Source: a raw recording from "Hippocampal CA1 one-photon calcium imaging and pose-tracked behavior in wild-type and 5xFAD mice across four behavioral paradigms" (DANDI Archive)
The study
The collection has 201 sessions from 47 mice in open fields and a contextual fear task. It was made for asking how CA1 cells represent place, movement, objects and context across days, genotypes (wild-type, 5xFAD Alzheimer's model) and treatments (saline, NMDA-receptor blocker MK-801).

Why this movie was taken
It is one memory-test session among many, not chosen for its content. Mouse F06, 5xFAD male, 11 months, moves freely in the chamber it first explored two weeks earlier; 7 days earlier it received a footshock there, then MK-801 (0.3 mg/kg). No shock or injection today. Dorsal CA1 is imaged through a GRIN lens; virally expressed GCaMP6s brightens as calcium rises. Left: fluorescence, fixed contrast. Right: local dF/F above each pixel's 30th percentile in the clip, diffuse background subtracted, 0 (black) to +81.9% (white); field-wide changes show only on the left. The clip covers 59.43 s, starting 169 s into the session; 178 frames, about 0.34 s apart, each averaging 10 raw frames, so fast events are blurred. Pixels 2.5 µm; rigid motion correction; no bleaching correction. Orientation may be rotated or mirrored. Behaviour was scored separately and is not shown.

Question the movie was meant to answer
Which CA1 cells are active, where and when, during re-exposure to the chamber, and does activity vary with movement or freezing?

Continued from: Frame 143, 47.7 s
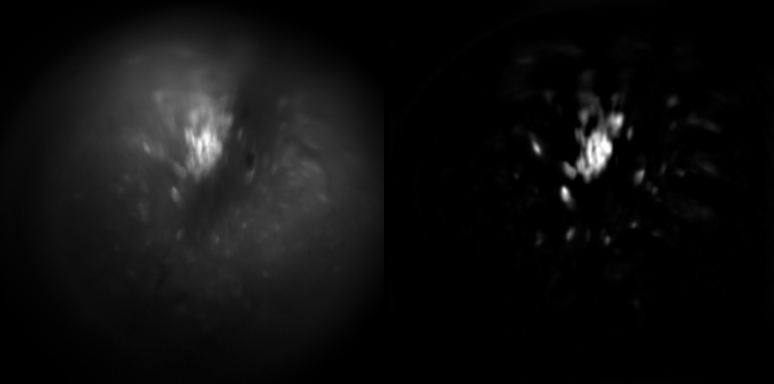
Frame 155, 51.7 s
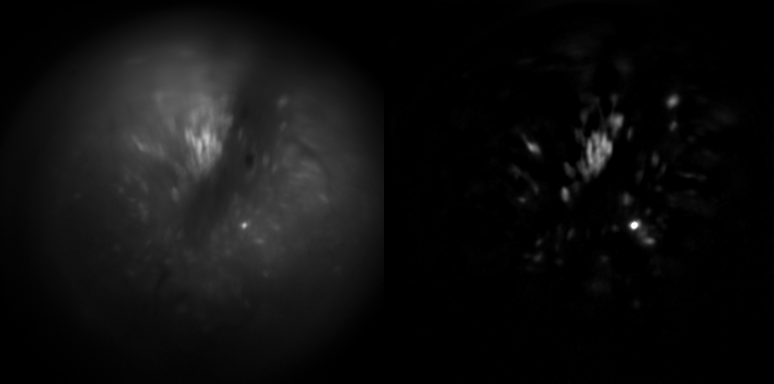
CA1 resumes scattered, cell-by-cell recruitment while the large event beside the upper vessel winds down. Its core keeps dimming in place in both signals without spreading again. This four-second fall is slower than one GCaMP6s transient usually decays, so firing is probably tapering or calcium clearance is slow after heavy loading. The soma just below it fades in parallel.

Between 49.0 and 49.7 s, a faint soma right of the vessel's lower end jumps to become the brightest cell, as expected from an intense burst, and stays bright through 51.7 s, suggesting continued firing. Neighbours form an oblique chain below it. The surrounding haze fades sooner than the soma, so it is probably not just scatter from that cell but includes defocused cells or processes.

Low left-flank cells and an elongated right-flank source also brighten by 49.7 s, then weaken; a source beyond the upper vessel builds until about 51 s. This recruitment starts after freezing ends at 48.0 s and carries on into the next bout, scored at 49.6-50.6 s, so it spans movement and rest. The number of active distant sources about doubles from its low near 45-48 s, so any dampening was brief. The separate decays argue against a uniform focus shift.

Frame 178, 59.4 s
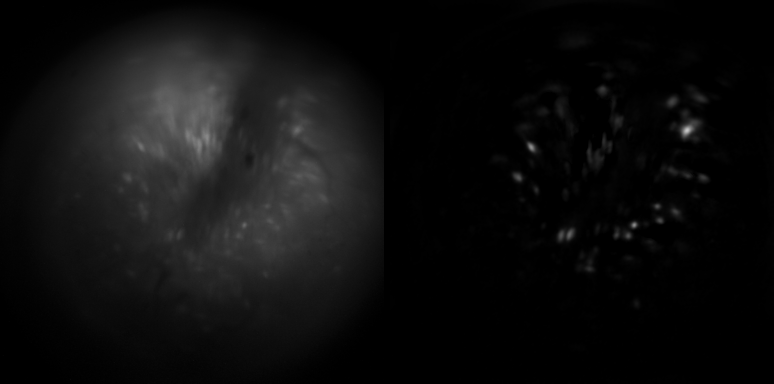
CA1 returns to shifting, sparse recruitment as the large event beside the upper vessel almost ends. Its core fades without spreading again, leaving faint dF/F streaks by 59.4 s. Such a slow recovery probably reflects tapering firing and prolonged calcium clearance. At 53.4-54.8 s small sources switch on beside the upper vessel, at the edge of tissue the event crossed more than ten seconds earlier, so that tissue is not left silenced. This argues against a classic spreading depolarization; a virally induced calcium wave, a brief confined seizure-like event or unusually strong normal firing remain possible.

The bright soma right of the vessel's lower end dims over several seconds, too slowly for one GCaMP6s transient, so it probably keeps firing at a falling rate. A row of separate somata lights up on both sides of the vessel's lower end, one at its left end by 54.4 s and most of the rest at 55.4-55.7 s, in the region of the earlier row. Cells farther right join by 56.7 s. The row's left pair weakens by 58.1 s, then re-brightens by 59.1 s, favouring repeated, separately timed bursts over a travelling wave.

One left-flank cell jumps at 57.1 s, another near 59.1 s, and a right-flank source from 58.8 s. The row forms while the mouse moves; some of these last rises come after freezing is scored again from 58.6 s, so firing is not confined to movement.

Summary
CA1 pyramidal cells combine CA3 and entorhinal input. When they fire bursts, calcium enters and GCaMP6s brightens their somata, then fades over a second or more. In this movie, sparse ensembles turned over within seconds. Cells on both flanks of the probable vessel joined stepwise from 12.8 to 16.5 s, then handed activity on until about 23.5 s. Firing probably subsided to a low near 32.2 s, when both dF/F and diffuse fluorescence had fallen. About ten scattered somata then brightened by 33.6 s, suggesting shared input.

From 33.6 s, a broad group beside the upper vessel became intensely active, reaching about 150 by 270 µm. Its raw signal clipped from about 34.6 s, its front moved toward the field centre at roughly 30 µm/s, with pauses, until about 42 s while its rear recovered, and it faded to faint streaks by 59.4 s. Such slow, confined waves are a known consequence of viral GCaMP expression in CA1 [PMC11265795], and a wild-type mouse in the same test shows one. Distant cells kept switching on and off separately but were fewest near 44-48 s, when the mouse was mostly frozen, and recovered by 50 s. Nothing suggests a field-wide seizure.

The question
The movie and the separate behaviour score answer this in part. Sources were active on both flanks and at the vessel's lower end throughout, with broad recruitment at 12.8-16.5 s (still active at 19.8 s) and from 20.5 s, a lull near 32.2 s, new recruitment by 33.6 s, the large event (strongest near 41-43 s) and scattered activity to 59.4 s. Activity does vary with movement. Outside the large event, fast rises were commoner in movement than in freezing (about 6.5 against 3.9 per 0.34 s) and followed the body-motion index (r about 0.6 in 2 s bins; among the strongest 1 in 30 when the two records are shifted in time). The recruitments near 13 and 20.5 s began within about a second of freezing ending. The link rests heavily on the three busiest bins (r about 0.3 without them), cells also switched on during freezing, and the lull came mostly during movement. This mouse's earlier clip showed the same link, but clips from four other mice did not clearly. Slow GCaMP6s and small focus shifts during movement also limit it.

The mouse froze at least as much in its clip from before any shock, so freezing here cannot be read as shock memory. Its position is not given, so place coding cannot be judged, and single clips from a few mice cannot show effects of genotype or MK-801.

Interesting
1. A slow, confined calcium event travelled along the vessel's left side (33.6-59.4 s; clearest at 41.0 s). A virally induced calcium wave fits its size, speed and lack of concentric spread; a focal seizure-like discharge, local depolarization or unusually strong firing remain possible. A saline-treated wild-type mouse in the same test had a travelling event too, so amyloid and MK-801 are not required. I am confident it occurred, but only moderately of its cause. Local field and DC recordings, lower viral dose or transgenic GCaMP, and unclipped data could test this.

2. The large event partly overlapped the earlier V-shaped group (compare 19.8 and 41.0 s), covering about two-fifths of it, and a bright patch appeared in about the same place in this mouse's clip two weeks earlier. This may be a lasting hyperexcitable patch, or just dense labelling or favourable focus. I am moderately sure of the recurrence, but not of excitability. Repeated sessions, two-photon imaging and expression and amyloid histology could test this.

3. Cells near the vessel's lower end and one left-flank soma recurred (34.2, 41.0 and 59.4 s). One lower-end soma rose at least seven times from 31 to 59 s, both in movement and in freezing, so it is not tied to one of those states. I am moderately sure of its identity. Cell extraction, tracked position and shuffled-time controls could test what it represents.

